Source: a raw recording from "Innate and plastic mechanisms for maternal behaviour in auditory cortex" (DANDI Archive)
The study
Pup-naive virgin female mice can learn to retrieve isolated, calling pups while co-housed with a mother and litter. The authors imaged calcium in excitatory or inhibitory neurons of female auditory cortex during tones, pup calls and tempo-morphed calls, asking how much of the sensitivity to calls is innate and how experience and oxytocin shape it.

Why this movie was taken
It is one of many recordings made to compare responses before and during co-housing; this one precedes co-housing. It is in vivo two-photon imaging of inhibitory neurons in a C57BL/6 female; a cell brightens as calcium rises with firing. The indicator is not named. Prototypical calls (with the most common interval between syllables) and non-prototypical calls were played; the session name suggests j8a (prototypical) and j1a and j3a (non-prototypical). Sound times are not stored, so brightening cannot be matched to a call. One grey panel, 232 frames about 0.26 s apart (0 to 59.14 s), excerpted from raw frames 527-760 of 1220. Running mean of 3 frames (0.8 s), slight smoothing, fixed contrast, 1.5-fold enlargement; no motion or bleaching correction. Scale not recorded; the picture may be rotated or mirrored. The excerpt was not chosen for its content and may be uneventful.

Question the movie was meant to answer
Do inhibitory neurons in a naive female's auditory cortex change in calcium while pup calls are played, and if so which cells, when and how alike?

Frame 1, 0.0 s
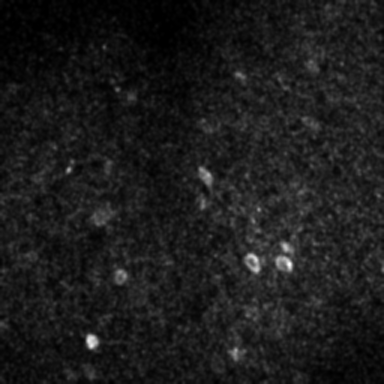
These are inhibitory neurons in the auditory cortex of a virgin female with no pup experience, and they are sparse, as expected of GABA-releasing cells, which make up roughly a fifth or less of cortical neurons in other work. Excitatory neurons and glia fill the dark tissue between them but presumably carry no indicator. Sound drives interneurons through thalamic and local excitatory input; their spikes open calcium channels, and they release GABA that limits how strongly and how long neighbouring neurons fire. The experiment asks whether pup calls engage this inhibition before co-housing, and whether cells respond together or individually.

About half a dozen somata stand out. Two neighbouring cells and a dimmer, isolated one are rings, because the indicator fills the cytoplasm but is largely excluded from the nucleus. Another is bright throughout, with a faint thin process that may be its neurite. It could be firing, but heavy expression, indicator inside the nucleus or a section missing the nucleus would look the same. Diffuse somata probably lie partly out of focus, and the faint haze between cells is probably dendrites and axons. One frame gives resting brightness, not activity; each cell's later rises must be judged against its own level here.

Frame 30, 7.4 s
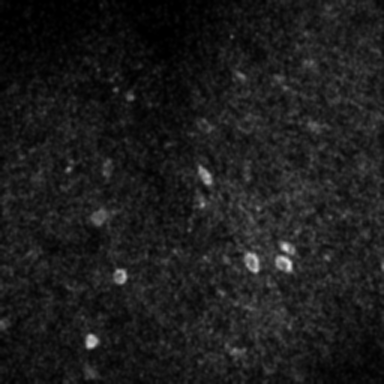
Two inhibitory neurons are probably firing in bouts that partly coincide. The compact cell brightens by 1.0 s, loses almost half its signal by 2.6 s, peaks again at 4.4 s, is dim at 6.1 s and makes a smaller rise near 7 s. The isolated ring cell misses the first bout but doubles between 3.1 and 3.9 s, slightly ahead of the compact cell, falls back within about 2 s and rises again near 7.2 s. Its ring keeps the same shape as it brightens, so calcium entering with spikes explains the rise better than a new section. Falls over one to two seconds fit calcium being pumped out and buffered once spiking slows.

The small cell beside the ring pair gains about half at the same two moments and the left cell of the pair a quarter or more, while the right cell changes little. A shared drive that reaches some cells more than others would look like this. The haze between cells also brightens slightly, so a small movement may contribute. Whether calls or spontaneous activity drive the bouts cannot be told. The star-shaped soma fades over this interval.

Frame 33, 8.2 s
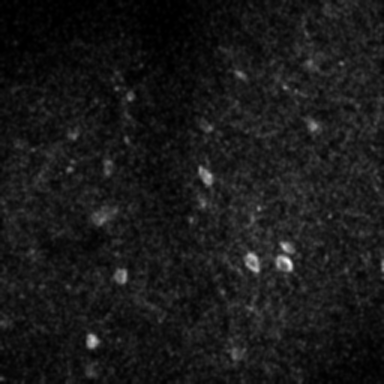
The inhibitory neurons show no clear new burst here, and the two most active ones quieten together. The compact interneuron loses about a quarter of its signal from its small peak near 7 s and the isolated cell about a third, as expected if both have slowed their spiking and are clearing calcium.

The tissue has probably also moved slightly in depth, as it can in an awake mouse when it breathes or shifts posture. The isolated cell's dark nuclear centre fills in by 7.9 s, the diffuse soma above it spreads into an elongated shape, the small cell beside the ring pair loses its internal structure, and thin processes come into view between cells. Calcium changes brightness but would not redraw so many outlines within 0.8 s, so part of the isolated cell's dimming may be a section nearer its edge. The ring pair remains nearly steady. A faint soma far above the pair more than doubles from about 7 s, which could be activity or a better-centred section.

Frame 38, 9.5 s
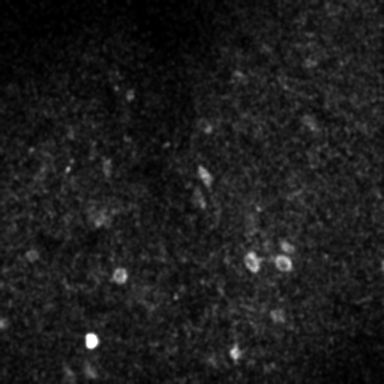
The compact interneuron is probably firing a strong new burst. It starts from a trough at 8.2 s, is already brighter at 8.4 s, and reaches the display's ceiling by 9.2 to 9.5 s, having more than doubled, so the true size and peak of the rise are hidden. A climb over about a second suggests spikes adding calcium faster than the cell clears it, although frame averaging blurs the onset.

It is not alone. The star-shaped soma begins to brighten about half a second later, from about 9.0 s, and has more than doubled by 9.5 s. A round soma far beyond the isolated interneuron and one below the ring pair emerge, and the isolated cell gains about two fifths. A drive shared by several inhibitory neurons would explain this clustering. The plane is also shifting, since the isolated cell's dark nucleus reappears and a thin process appears between the ring pair, so the faint somata may simply have been carried into view. The compact cell keeps its position and gains far more than the ring pair, which does not rise.

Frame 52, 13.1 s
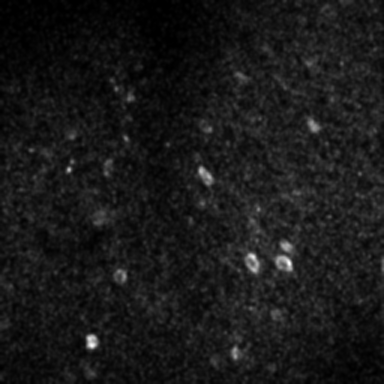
Two inhibitory neurons probably fired in overlapping bouts of different length. The star-shaped cell peaks near 10.0 s at about four times its level two seconds earlier, and is mostly back down by 11.3 s, as expected of a brief burst whose calcium is then cleared. It brightens without changing outline, which supports firing. The compact cell stays at the display's ceiling until 11.8 s, then falls by 12.5 s. Prolonged spiking or slow clearance from a very high peak could explain this, and the ceiling hides which.

The isolated interneuron dips as its nucleus fills in near 10.0 s, brightens again to about 11.5 s, then loses about half its signal by 13.1 s, together with the compact cell. The round soma far beyond it, visible with the burst, also disappears by about 12.3 s. A common drive being withdrawn is one explanation. Movement is another, because between 11.8 and 12.8 s a soma far above the ring pair brightens and sharpens, and it may be firing or better centred. The compact cell now shows a mottled interior, so its earlier uniform look was partly saturation. The ring pair stays nearly steady, so no response is shared by all cells.

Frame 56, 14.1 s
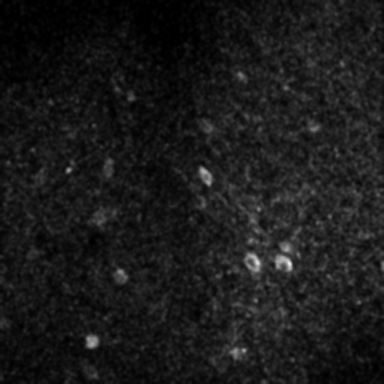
The star-shaped inhibitory neuron probably fires again while the compact and isolated cells clear calcium. The star-shaped cell brightens by about half to a peak near 13.6 s and is back near its starting level by 14.1 s. Its outline is still the same at 13.3 s, so calcium is plausible. A separate bright spot beside it and a spread outline at 14.1 s show that movement also affects it.

The compact interneuron loses about a third over the second, as expected after its long bout. The isolated cell stays dim and its dark nucleus fills in near 13.8 s, so part of its low level may be a section nearer its edge. The right-hand cell of the ring pair opens into a horseshoe, the round soma below the pair fades, and thin processes, probably dendrites or axons, appear above it. These fit a shift in depth, although calcium entering the processes could help reveal them.

The soma far above the pair halves as the plane moves, so its rise near 12.8 s may have been better centring rather than firing.

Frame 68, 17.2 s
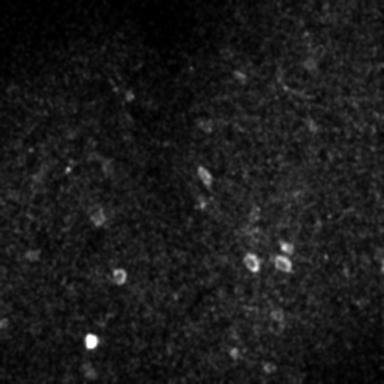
The compact interneuron is probably firing another strong burst. Its calcium creeps up from 14.1 s, climbs more steeply from about 15.1 s and reaches the display's ceiling over most of its soma by 16.9 s, so spiking probably outpaces clearance again. Its rises so far are unevenly spaced, but without sound times they could reflect calls, spontaneous activity or arousal.

The isolated interneuron rises beside it, gaining about four fifths between 14.1 and 15.9 s, and the faint soma far beyond it returns at about the same time. This is the second time these cells have brightened with the compact cell, so a partly shared drive is plausible. The isolated cell's dark nucleus is already visible at 14.6 s, before most of its gain, so a new section does not explain the whole rise.

The tissue is still moving. The right-hand cell of the ring pair closes from a horseshoe into a full ring and the star-shaped soma, after a weak flicker near 15 s, shrinks. A small soma emerges beyond it from about 16.4 s. The ring pair itself gains little.

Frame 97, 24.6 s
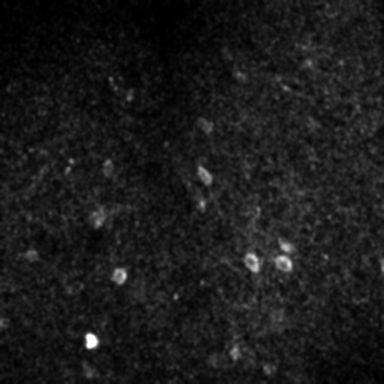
The compact interneuron probably fires in closely spaced bursts rather than continuously. Its calcium holds the display's ceiling until about 18.9 s, sags near 19.6 s, recovers by 20.5 s, drops by at least a third to a trough near 21.5 s, recovers by about 23 s, sags again at 23.8 s and returns to the ceiling by 24.6 s. These partial troughs suggest that spiking pauses long enough for pumps to remove some calcium before the next burst. The ceiling hides the peaks, and such swings over two to three seconds need not follow individual calls.

Other inhibitory neurons are active too. The star-shaped cell roughly doubles near 18.0 s and gains again near 20.8 s, each time fading within about a second, and the small soma beyond it brightens with the first of these. The isolated interneuron gains up to half near 20.6, 22.7 and 24.6 s, close to the compact cell's recoveries. Movement contributes to its swings, since its nucleus fills in at 19.7 s and is open again at the first peak. The ring pair stays nearly steady.

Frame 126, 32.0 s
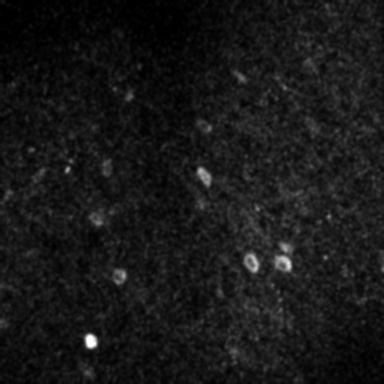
The compact interneuron probably keeps firing in repeated bursts. It holds the display's ceiling to about 27.5 s, softens near 28.5 s, recovers by 29.4 s, falls by at least a third to a trough at 30.5 s and is bright again by 31.5 s. Its patchy interior at 30.7 s is therefore probably a real dip in calcium, since its overall brightness falls and recovers over about two seconds while the ring pair stays nearly steady. So it does not rest on a plateau, and the ceiling hides any finer response to single calls.

The star-shaped cell probably fires twice, about doubling near 25.1 and 27.3 s while keeping its outline, then stays dim. The faint soma far beyond the isolated interneuron brightens to a peak near 26.4 s and is lost by 32.0 s, so it is brightest while the compact cell is at its ceiling. The isolated cell peaks near 26.9 s and then settles. Its nucleus fills in at 25.9 and 28.2 s and is open from 29.4 s, so movement in depth still limits how far its smaller changes can be read as calcium.

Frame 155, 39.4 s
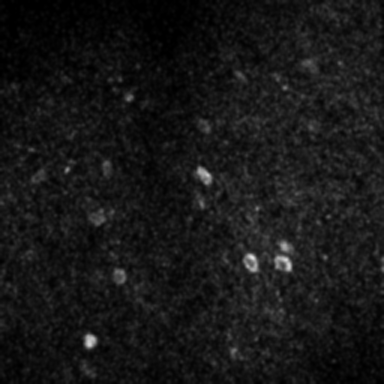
The compact interneuron fires one more strong bout and then ends its long active period. It dips again near 32.8 s, holds the display's ceiling from about 33.8 to 37.1 s, drops to a partial trough at 37.9 s, recovers briefly at 38.7 s and falls well below the ceiling by 39.4 s. Spiking has probably slowed or stopped after about 22 s of repeated bursts, so pumps now remove calcium faster than it enters. The brief recovery suggests a last short burst.

The faint soma beyond the isolated cell follows a similar course. It returns from 33.3 s, brightens twice between 34 and 37 s and fades by 39.4 s. Because it also appeared with earlier bouts of the compact cell, shared drive is more plausible than at any single appearance, although depth could still explain it.

The isolated interneuron loses about a third by 38.1 s as its nucleus fills in. It stays dim at 39.4 s with its nucleus open again, so its calcium may have fallen as well. The ring pair stays nearly steady, so the drop is not a whole-field loss of signal.

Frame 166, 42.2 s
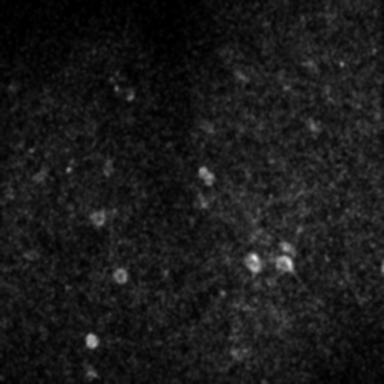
The compact interneuron has probably left its long active period, as spiking has slowed and pumps have cleared the load. It dims to its lowest level of the recording by 41.2 to 41.7 s, less than a third of its displayed peak, and is slightly brighter by 42.2 s. Meanwhile the isolated interneuron recovers by about half as the compact cell reaches its minimum, so the two cells separate here and a change of depth is a weak explanation for the compact cell's fall. The small recovery may be renewed firing or a change of section.

The tissue shifts abruptly, mostly between 41.0 and 41.7 s. The elongated soma above the ring pair breaks into two lobes, the left cell of the pair loses its clear nucleus, and the right one shows a tapering process by 42.2 s, probably the base of a dendrite or axon entering the plane. Both ring cells gain a bright rim patch, but such redrawn outlines point to new sections rather than shared firing.

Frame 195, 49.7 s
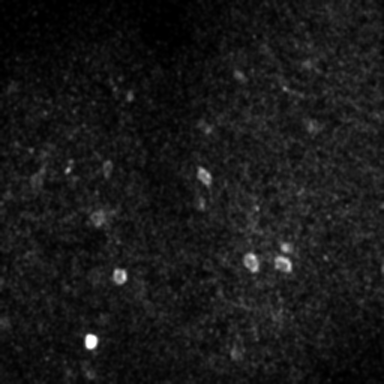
The compact interneuron has probably entered another strong, sustained period of firing. A small bout near 42.7 s is already over at 43.5 s, so it did not begin this rise. Its calcium then climbs steeply by 44.8 s, reaches the display's ceiling by about 46 s and stays there until 49.7 s. Spiking again seems to outpace clearance, after roughly 5 s at a lower level. The cell thus alternates between high and low calcium over seconds, which could reflect call playback, arousal or spontaneous drive.

The isolated interneuron brightens gradually over the same interval and peaks near 49.6 s, about two thirds above its level at 43.5 s. Its ring shape at that peak closely matches its shape in earlier bright phases, so added calcium is plausible, although its nucleus fills in briefly on the way. The diffuse soma above it brightens by about half near 47.4 s and then fades.

The elongated soma's two lobes become one body with a darker centre, and the left ring cell's nucleus reopens, both signs of depth movement. The ring pair gains only about a fifth over its usual level, far less than the compact cell.

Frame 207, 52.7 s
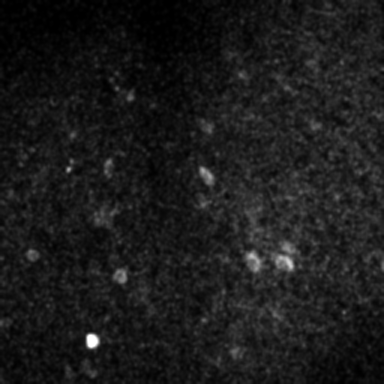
The compact interneuron probably keeps firing, though a little less strongly. It leaves the display's ceiling over part of its soma from about 50.2 s, partly recovers near 50.9 s, softens again near 51.6 s and refills by 52.7 s, while staying far above its level at 43.5 s. The ceiling still hides any call-by-call spikes riding on this high calcium.

A soma below the ring pair may have fired briefly. It emerges at 50.2 s, peaks near 50.7 s at about two and a half times its level a second earlier, fades through 51.7 s and is nearly lost by 52.2 s. The nearby ring pair changes little during its rise, which makes a calcium transient plausible, but this faint cell could still have been carried through the plane.

Movement in depth better explains the later changes. From about 51.2 s a faint soma far beyond the isolated interneuron emerges and becomes a small ring, while the isolated cell dims by about two fifths from its peak near 49.6 s. By 52.7 s the ring pair's nuclei partly fill in, the small cell beside it fades and the surrounding haze brightens.

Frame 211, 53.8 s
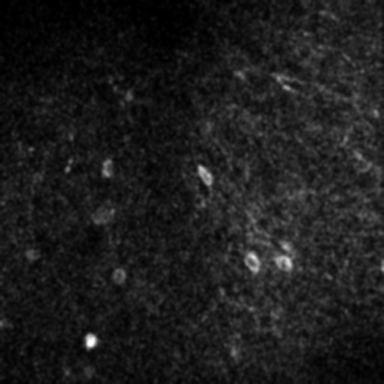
The fine branches of the inhibitory neurons probably become active together while the plane also shifts. From about 52.7 s the tissue around and above the ring pair brightens by about a third, and thin, partly forked processes, probably dendrites or axons, stand out and are clear by 53.5 s. The elongated soma above the pair gains about a fifth. In a tone recording from this same field, the same branches appear whenever this tissue brightens strongly, and the elongated soma brightens with or just after it. Calcium entering many branches, perhaps from a shared input, is therefore at least as good an explanation here as a new section. No sound time is available to link it to a call.

Movement is also clear. The left ring cell's dark nucleus reopens, the elongated soma gains a dark centre, and the isolated interneuron dims to about half its brightness of a few seconds earlier. A narrow soma beyond the diffuse one begins to brighten.

The compact interneuron does the opposite of the branches. It fills most of the ceiling at 53.0 s, then narrows to a bright core with a dimmer rim by 53.8 s, as spiking slows or its section changes. The ring pair does not rise with the branches.

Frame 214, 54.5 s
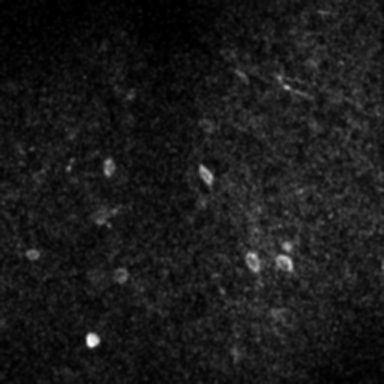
The compact interneuron reaches a partial trough at 54.0 s and begins to recover by 54.5 s. No part of its soma is at the display's ceiling at 54.0 s, and at 54.5 s most of it is still below, though far above its resting level near 41 s. Its active period has therefore probably paused rather than ended. A brief stop in spiking followed by a new burst fits, because its earlier troughs were equally deep, but a change of section could produce part of this dip.

The branches near the ring pair fade within half a second and those farther above persist as finer, straighter lines, while the surrounding tissue dims again. That decline is as expected if their calcium is being cleared.

The cortex is still moving in depth. The faint soma far beside the isolated interneuron sharpens into a small ring, the narrow soma beyond the diffuse one is now about twice its usual brightness, and the diffuse soma breaks into an irregular body with a short arm. The small cell beside the ring pair becomes a compact, round spot. The isolated cell stays dim, and the ring pair shows no rise.

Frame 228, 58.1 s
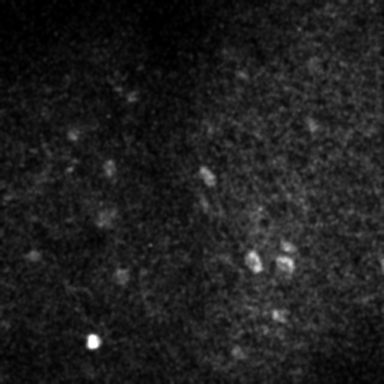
The compact interneuron resumes strong firing. Its calcium climbs back from the trough near 54 s and reaches the display's ceiling over most of its soma by about 56 s, where it stays, so its second active period also consists of bouts with partial pauses.

The fine branches briefly stand out again near 55.6 to 56.1 s as the tissue around the ring pair brightens slightly, in the same pattern as at 53 to 54 s. A second, weaker activation of these processes is plausible.

The star-shaped cell becomes visible again by 56.3 s, peaks near 56.8 s at almost double its recent level and then dims. The soma below the ring pair is almost lost at 56.8 s, returns by 57.6 s and is about three times brighter at 58.1 s. Brief, unsynchronised firing is possible, but so is each cell passing through the plane.

The plane has moved to a new depth rather than merely wobbling. The isolated interneuron has been at about half its earlier brightness since 53.5 s, while the narrow soma beyond the diffuse one and the small ring beyond the isolated cell peaked near 55.3 s. The ring pair gains slightly at 58.1 s, but the surrounding haze brightens too.

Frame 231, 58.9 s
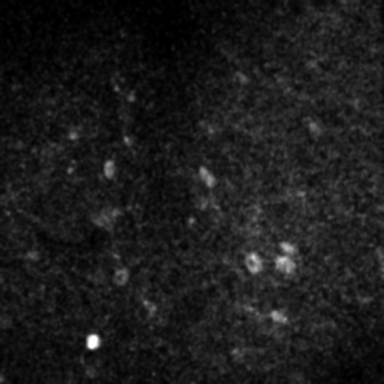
The compact interneuron probably remains in its second active period, about 13 s after first saturating, though it softens slightly near 58.6 s. The soma below the ring pair holds the brightest level it has shown, more than three times its level at 57.3 s, and lengthens. It may be firing, but its changing outline leaves a new section equally likely.

The cortex is again moving in depth: the isolated interneuron and the left ring cell regain dark nuclei, while the right ring cell forms a closed ring by 58.4-58.6 s and then turns mottled at 58.9 s. A small irregular body, perhaps part of a soma or dendrite, emerges between the isolated cell and the pair. The small cell beside the pair brightens by about half at 58.4-58.6 s and eases back. The haze between cells brightens by about a third at the same moment and fades with it, but without the branches that stood out near 53 s, so movement explains this better than a shared burst. The star-shaped cell fades.

Across the movie, one interneuron shows by far the largest sustained calcium changes, while the star-shaped and isolated cells probably fire in briefer bouts, some overlapping with it. Without sound times, none of this can be called a response to pup calls.

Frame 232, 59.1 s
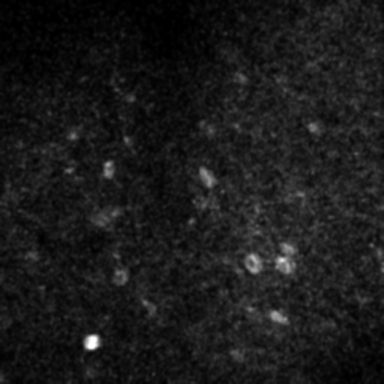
No inhibitory neuron shows a new calcium event in this last quarter-second. The compact interneuron is still near the display's ceiling, so its second bout is probably unfinished when the excerpt stops and its full length stays unknown. Its soma looks slightly broader with a softer rim, but a similar softening near 54 s reversed, so this is not evidence that calcium is being cleared.

The other changes fit continued small movement in depth. The right ring cell regains a dark centre, so its mottling at 58.9 s was a passing section. The small cell beside it dims as its outline blurs, and the irregular body near the isolated interneuron fades slightly. The nearer soma below the ring pair holds its brightness but becomes a smoother oval, which gives no support for renewed firing there. Strong, sustained calcium therefore remains clear in only one of these neurons.

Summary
Inhibitory neurons in auditory cortex turn excitatory input into GABA release that limits their neighbours' firing. Their spikes admit calcium, which pumps and buffers then remove. Here one compact interneuron dominated. It probably fired in short bouts around 1.0, 4.4 and 7 s and from about 8.4 to 11.8 s, then dimmed through 13-15 s. From about 15 to 39 s it fired in repeated bouts that reached the display's ceiling, separated by partial troughs near 19.6, 21.5, 30.5, 32.8 and 37.9 s. It was low from 39.4 to about 44 s. A second active period followed, with a trough near 54 s, and was unfinished at 59.1 s. The star-shaped cell probably fired one large burst near 10.0 s and smaller ones near 13.6, 18, 20.8, 25.1 and 27.3 s. The isolated ring cell doubled near 3.9 s and rose again near 7 s and in later bouts. Fine branches around the ring pair stood out together at 53-54 s and more weakly near 56 s. The ring pair changed little. The cortex also moved in depth, repeatedly and then lastingly from about 52.5 s, so faint somata that come and go remain uncertain.

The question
The movie answers only partly. Inhibitory neurons in this pup-naive female do change in calcium: the compact cell strongly and repeatedly, the star-shaped cell in brief bursts, and the isolated ring cell probably in moderate bouts. They are alike only in part. The isolated cell rises with the compact cell near 4, 7 and 15 s but separates from it near 41 s, the star-shaped cell joins near 10 s, and the ring pair hardly takes part. The movie cannot say whether pup calls drive any of this, or whether prototypical calls are preferred, because sound times are missing. In a tone recording from the same field the compact cell also rises and falls severalfold over seconds, so its swings are not peculiar to pup calls. The display ceiling would also hide call-by-call responses in this cell.

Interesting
First, the compact cell alternates over seconds between low calcium and active periods of 15 to 24 s built from shorter bouts. Locomotion or arousal could set these periods. In mouse visual cortex, running raises activity in several interneuron classes (PMC5030095). I am fairly sure of the alternation and unsure of its cause. Unsaturated traces compared with sound times, pupil size and running would test it.

Second, the compact cell shows no dark nucleus even when dimmest, unlike the ring cells. Indicator may have entered its nucleus, or the plane may miss the nucleus. In other work nucleus-filled neurons respond less (PMC9699699), whereas this cell changes most, so damaging overexpression is not well supported. My confidence is low. A depth stack and histology would decide.

Third, the branches that appear at 53-54 s match those that brighten in the tone recording, where the elongated soma brightens with or just after them. Here that soma gained only about a fifth. This may be a weak shared input to inhibitory dendrites, or partly a new section. A second, calcium-independent label imaged together with the indicator would separate the two.

